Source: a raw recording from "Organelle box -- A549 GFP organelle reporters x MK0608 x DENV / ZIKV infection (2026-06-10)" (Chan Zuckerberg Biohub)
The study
Live A549 human lung adenocarcinoma cells carrying a GFP organelle marker and an mCherry virus reporter are imaged with or without virus, in the antiviral MK-0608 (an inhibitor of viral genome replication) or its solvent DMSO.

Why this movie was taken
It is one of 16 fields of the dengue-infected, DMSO vehicle condition (well C2), in a collection comparing infection and drug arms; it was not chosen for what it shows. Top left: GFP-TOMM20, mitochondrial outer membrane. Top right: label-free phase, one plane. Bottom left: mCherry reporter pAL40, a dengue infection sensor; from general knowledge, not the record, such sensors are anchored in the endoplasmic reticulum and move to the nucleus once the viral protease cuts them. Bottom right: merge, GFP green, mCherry magenta. Spinning-disk confocal, 0.352 µm per pixel. Only four frames, at 0, 6, 12 and 18 h after the first; filming began a few hours after virus was added, dose not given. GFP is a maximum projection that may not span the whole cell depth. Display uses gamma 0.7 and fixed contrast, and bright parts can saturate. Bleaching, drift and focus are uncorrected; cells can move, divide or detach unseen between frames.

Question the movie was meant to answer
Do the sensor's distribution and the mitochondria change over 18 h in dengue-infected, vehicle-treated cells, and if so when and in which cells?

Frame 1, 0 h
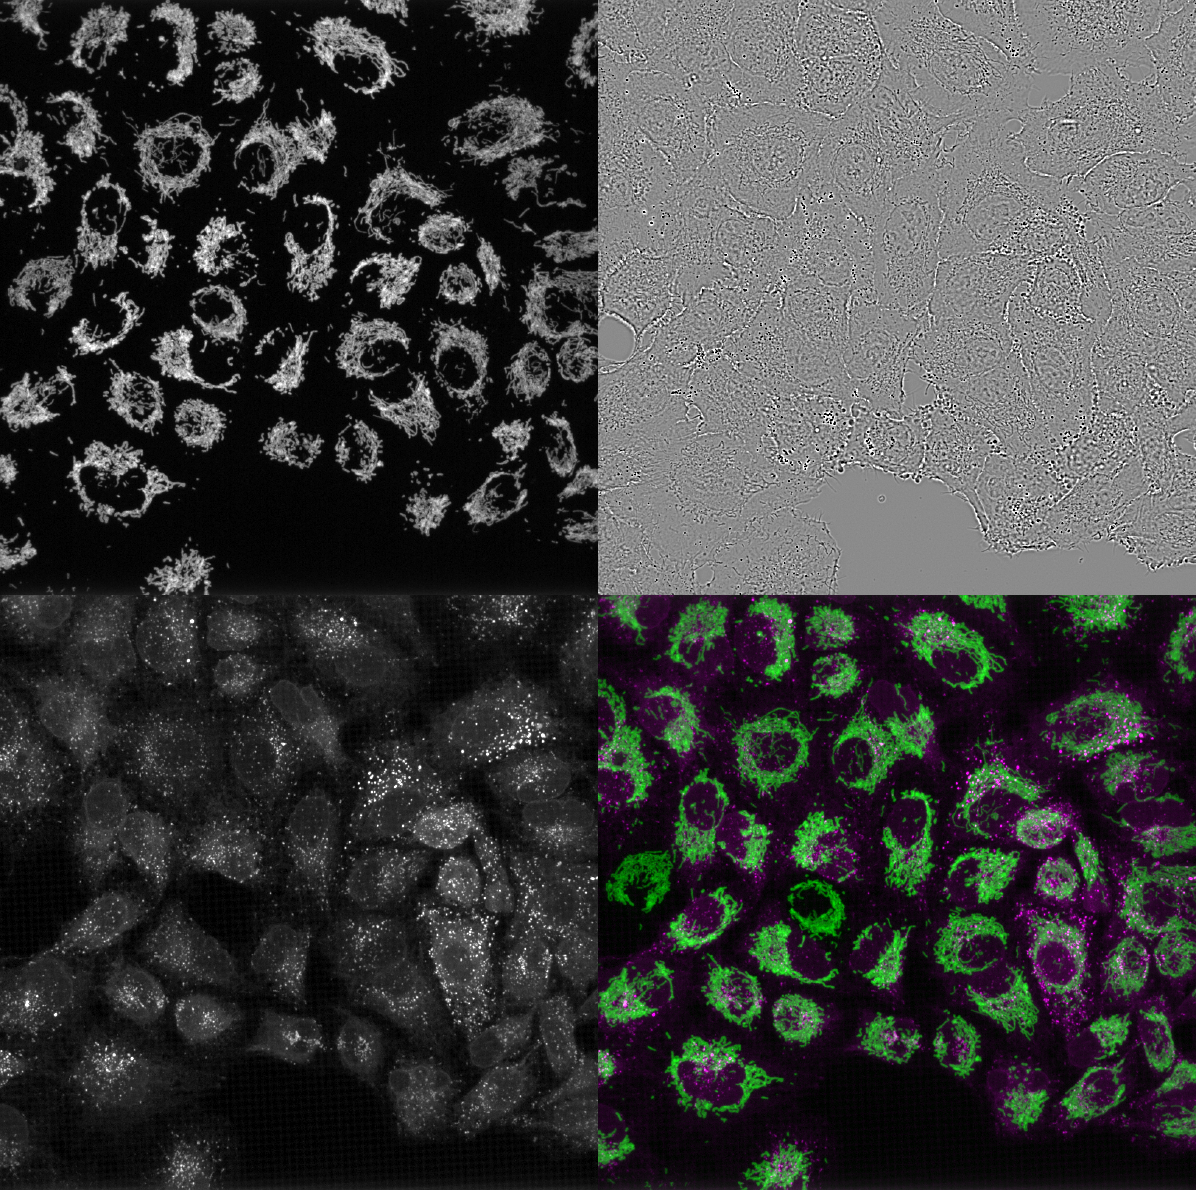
These A549 cells form a nearly confluent epithelial sheet with a cell-free gap along one edge, and they appear to be at an early stage, before any widespread response to dengue. The virus translates its polyprotein at the endoplasmic reticulum, where the viral protease NS2B-3 cuts it and replication compartments form. A sensor of this kind usually sits on that membrane until the protease frees its mCherry to enter the nucleus, so nuclear signal would report viral protein production rather than virus entry. With only DMSO present, nothing should block genome replication.

Most cells hold the sensor as a dim cytoplasmic haze plus bright puncta, perhaps lysosomes storing acid-resistant mCherry. Some nuclei are faintly outlined, and a few compact or brightly labelled cells show signal over the nucleus, but cell thickness could explain this, so I would not call them infected. At least two cells have mitochondria but almost no sensor, and infection there would go unreported.

TOMM20 marks tubular mitochondria packed around or to one side of the nucleus, with short pieces farther out. In other work, dengue has been reported both to elongate and to fragment mitochondria. This mixed network is the starting point for comparison, though not a true uninfected baseline, since virus was added hours earlier.

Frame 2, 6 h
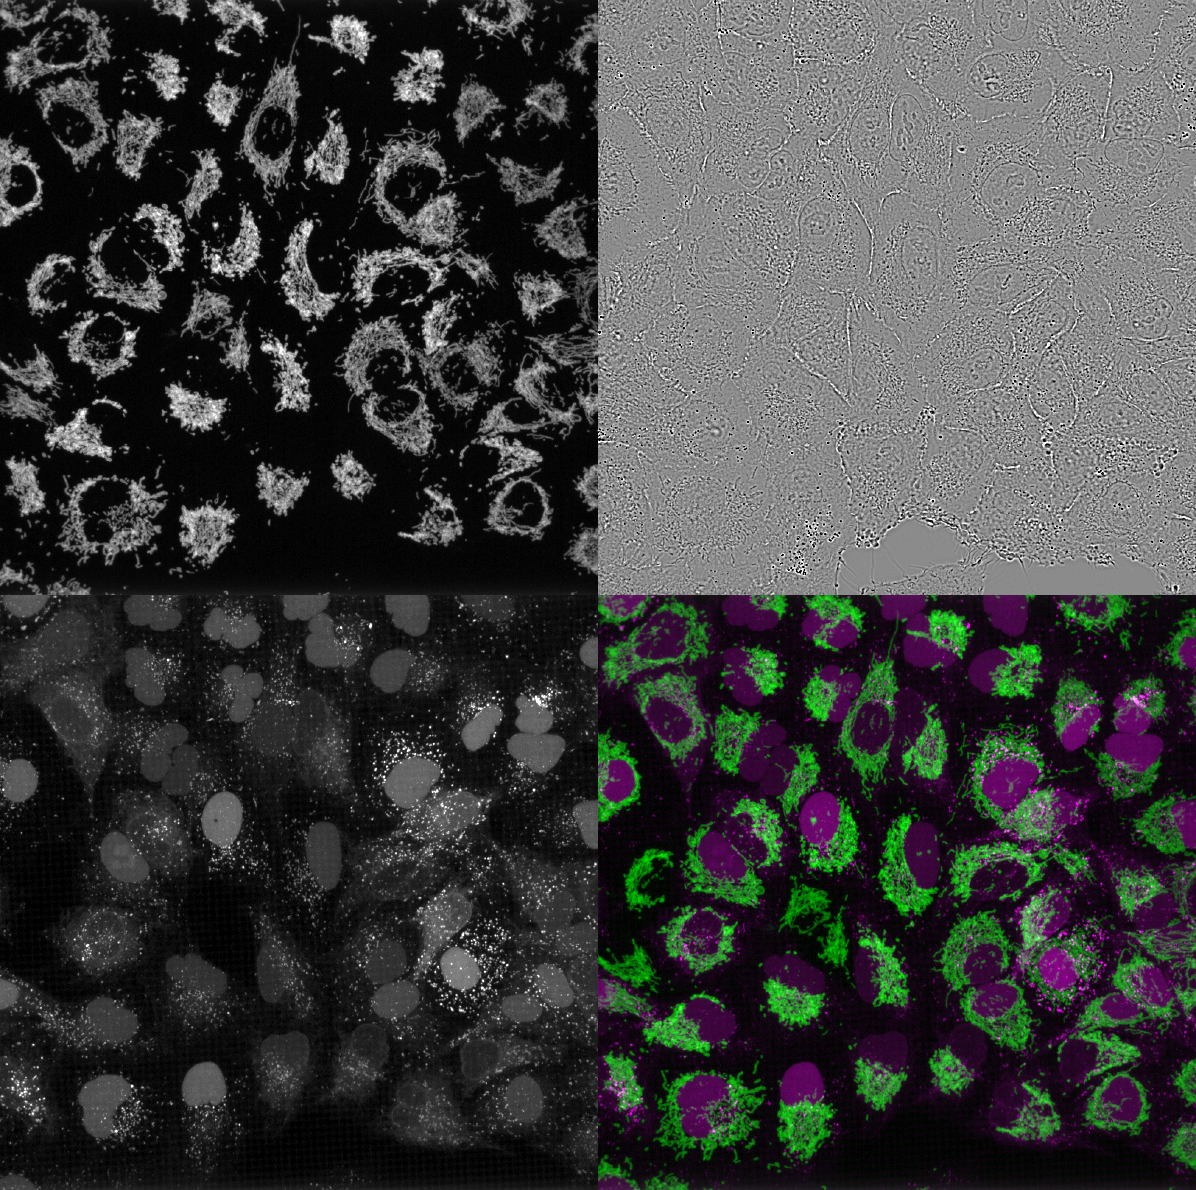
The dengue protease has probably become active in most of these cells. Their nuclei, at best faintly outlined six hours ago, now fill with sensor while the surrounding haze fades, as expected if mCherry is cut from the endoplasmic reticulum and imported. Such a widespread switch within one interval suggests infection mainly by the original inoculum, with little need for cell-to-cell spread. Nuclear brightness varies widely, partly through sensor expression. Roughly a fifth to a quarter of about 50 readable cells still keep mostly cytoplasmic sensor or are ambiguous, several with a rim around a dim nucleus, so they are late or uninfected; some with little sensor remain unreadable. Cytoplasmic puncta persist, consistent with mCherry in lysosomes beyond the protease's reach.

Several nuclei look indented or lobed, often with mitochondria beside the indentation. Replication compartments may be pressing there, though overlapping nuclei could mimic this. Mitochondria remain largely tubular, but more now cluster to one side of the nucleus, with short rods in some cells, so wholesale fragmentation has not followed. The sheet has also spread into much of the gap, so these cells still move.

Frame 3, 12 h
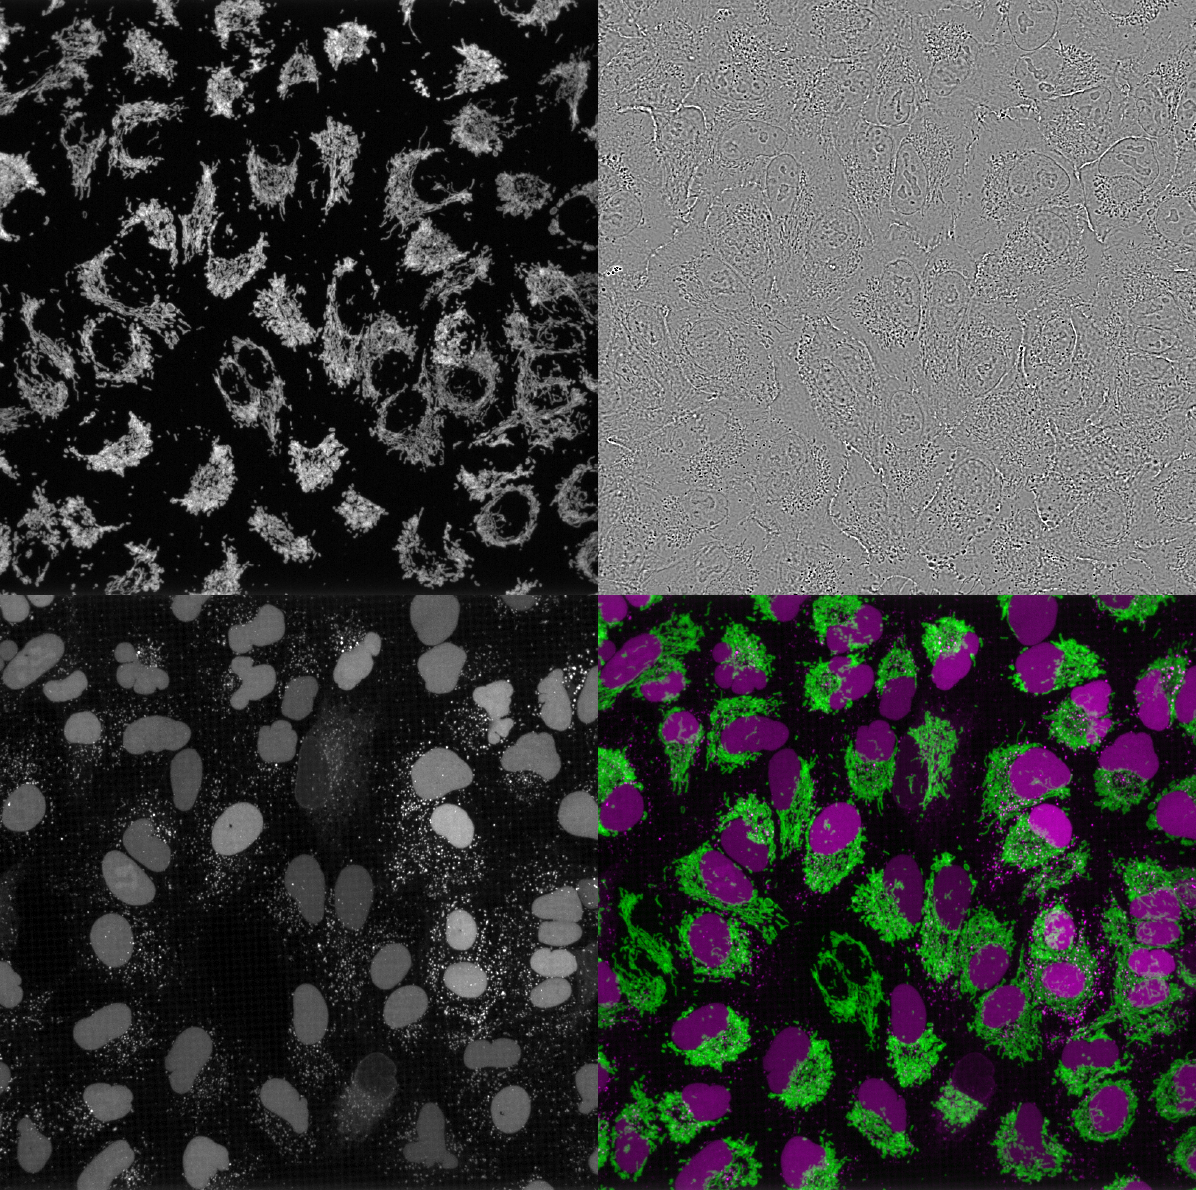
The dengue protease now appears to be outpacing sensor supply in nearly every readable cell. Nuclei have become brighter and more evenly filled, and the surrounding cytoplasmic haze has almost gone, as if new sensor is cut and imported soon after it is made. Two cells, one in the upper middle of the sheet and one lower down, still hold cytoplasmic sensor, and the lower one has a rim around a dim nucleus, as expected for uncut sensor in the nuclear envelope. They are probably uninfected or late. At least two sensor-poor cells, known only by their mitochondria, cannot be read, nor can cells at the field's margins that show haze but no nucleus.

Mitochondria remain tubular, mostly as crescents or caps beside the nucleus. Because both unswitched cells also have one-sided mitochondria, this clustering cannot be credited to infection alone. Many nuclei stay indented or lobed, though overlap could still contribute. The sheet has closed its remaining gap, with no widespread rounding or detachment, so the infection signal precedes any obvious cell death here.

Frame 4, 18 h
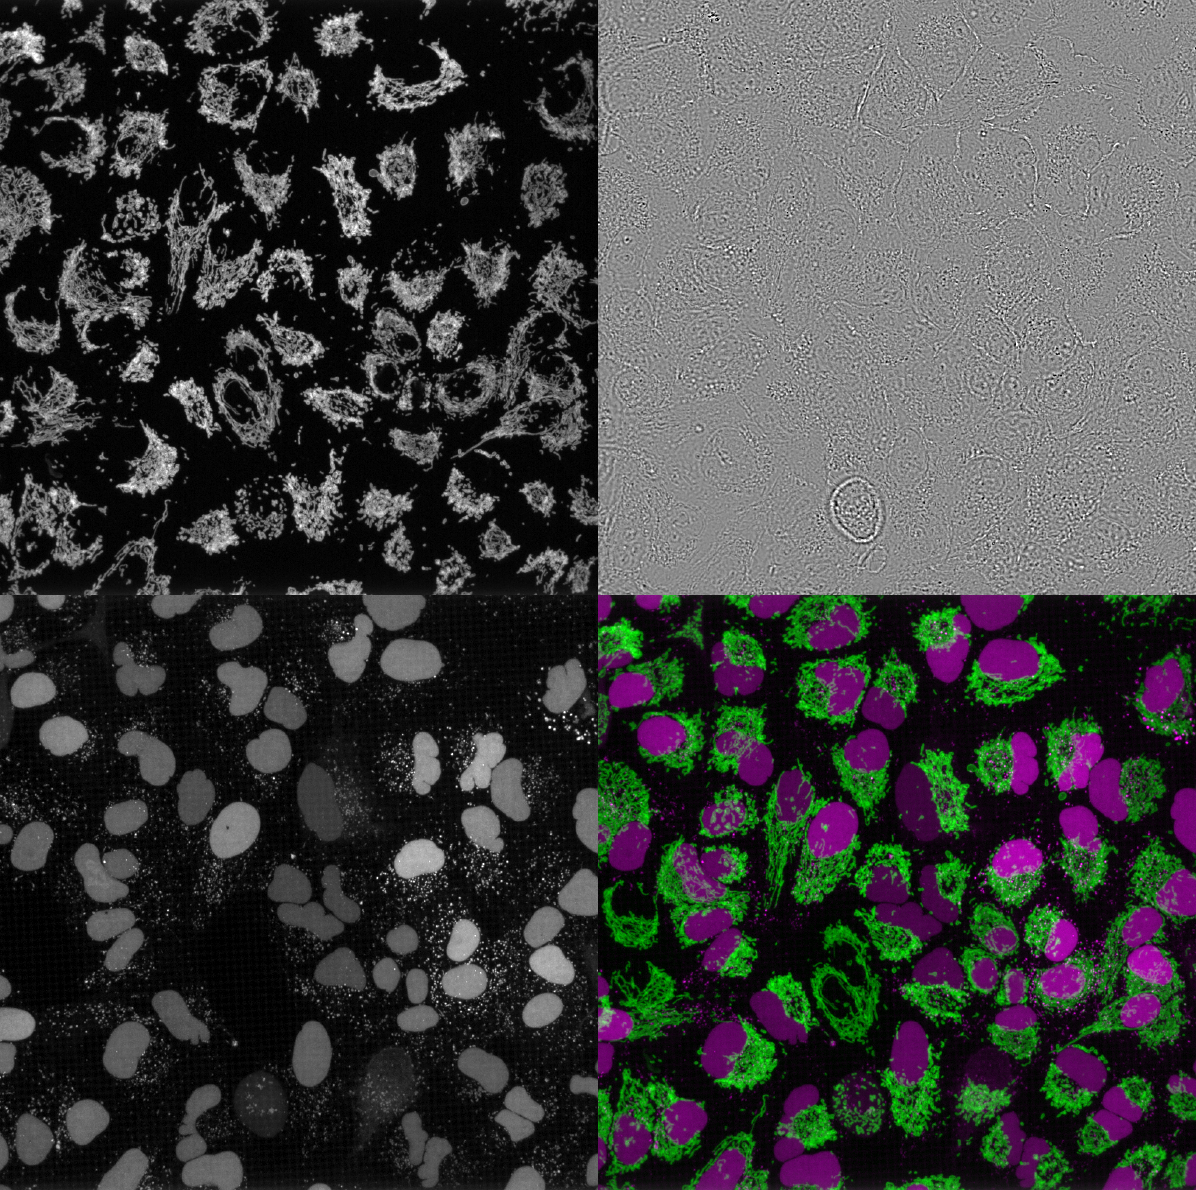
Dengue protease activity has probably now reached one of the two holdouts. The upper-middle cell, which kept its sensor in the cytoplasm at 12 h, now has a filled nucleus, about twice as bright, with only a faint haze beside it, so it was late rather than resistant. Delayed replication or second-round infection could explain this. The lower holdout still keeps cytoplasmic sensor around a dim nucleus. Elsewhere the switch has held, and the sensor-poor cells, at least three now, stay unreadable.

Infected cells probably still divide. Where two filled nuclei of about 180 to 190 µm² lay at 12 h, four of roughly 90 µm² now sit together, at similar brightness, as expected if both cells divided and their daughters re-imported cut mCherry, though no division was caught. Near the lower holdout, one cell has rounded up, with dim sensor spread through it and short, scattered mitochondria. This fits mitosis, when the nuclear envelope opens and mitochondria fragment, but early death is possible.

Most other cells keep tubular, often one-sided mitochondria, with shorter pieces in a few. Over 18 h, sensor relocation is therefore far clearer than any common mitochondrial response.

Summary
Dengue makes its proteins at the endoplasmic reticulum, where the viral protease probably cuts the anchored sensor and lets its mCherry enter the nucleus. At 0 h, a few hours after virus was added, most A549 cells held the sensor as cytoplasmic haze and puncta, with no clear nuclear filling. By 6 h most nuclei had filled to differing degrees while roughly a fifth to a quarter lagged or were ambiguous, suggesting that the original inoculum reached most of the sheet. By 12 h nearly every readable nucleus was filled and the haze almost gone, as if cutting kept pace with sensor synthesis; two cells still held cytoplasmic sensor. By 18 h one of these had switched and the other had not. Mitochondria, already often one-sided at 0 h, stayed mainly tubular, with more caps beside nuclei later. The sheet closed its gap by 12 h, and small grouped nuclei at 18 h suggest continued division. One cell had rounded by 18 h, in mitosis or early death, but no widespread detachment was seen.

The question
The sensor's change is clear: it moves from cytoplasm to nucleus in most cells between 0 and 6 h and in nearly all readable cells by 12 h. One late cell switches between 12 and 18 h, a lower one remains unswitched, and sensor-poor cells cannot be scored. Two uninfected vehicle fields show no such filling through 18 h, so the switch can be credited to infection with fair confidence. In two infected fields given MK-0608, few nuclei had filled by 6 h but many had by 18 h, as if the drug delayed the signal without abolishing it; each arm is one well. Another field of this well repeats the early switch, with a patch of neighbouring cells still unswitched at 18 h. Six-hour gaps hide exact onset times. Mitochondria show no common fragmentation or elongation: short pieces stay near a tenth of the network here and in uninfected fields, by a coarse measure. One-sided mitochondria are also common in uninfected sheets as they crowd, so they are not a dengue-specific response.

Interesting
1. Many switched nuclei are indented or lobed from 6 h, often with mitochondria in the hollow; about a third are clearly non-convex at 12 and 18 h. Uninfected nuclei look mostly smooth by eye, but their faint outlines prevent a fair count. Related flaviviruses gather replication vesicles on one side of the nucleus in A549 cells (PMC13288479), so compartments might press there; overlap, abnormal division or normal variation remain possible. Confidence is moderate in the shapes, low in the cause. Label lamin, double-stranded RNA and microtubules in three dimensions in all arms.

2. Cytoplasmic puncta dim by about a quarter over 18 h without becoming fewer. Uninfected fields dim by about 15%, so bleaching or focus may explain much of it. If the puncta are lysosomes, cutting could also divert mCherry from them to the nucleus. Confidence is low. Co-label LAMP1, and follow puncta with a cleavage-resistant sensor.

3. Four small, filled nuclei at 18 h lie where two larger ones lay at 12 h, suggesting that cells divide after the protease becomes active, perhaps passing replication compartments to both daughters. Confidence is moderate for division, low for inheritance. Image every 10 minutes with a chromatin marker, then stain the daughters for viral RNA.

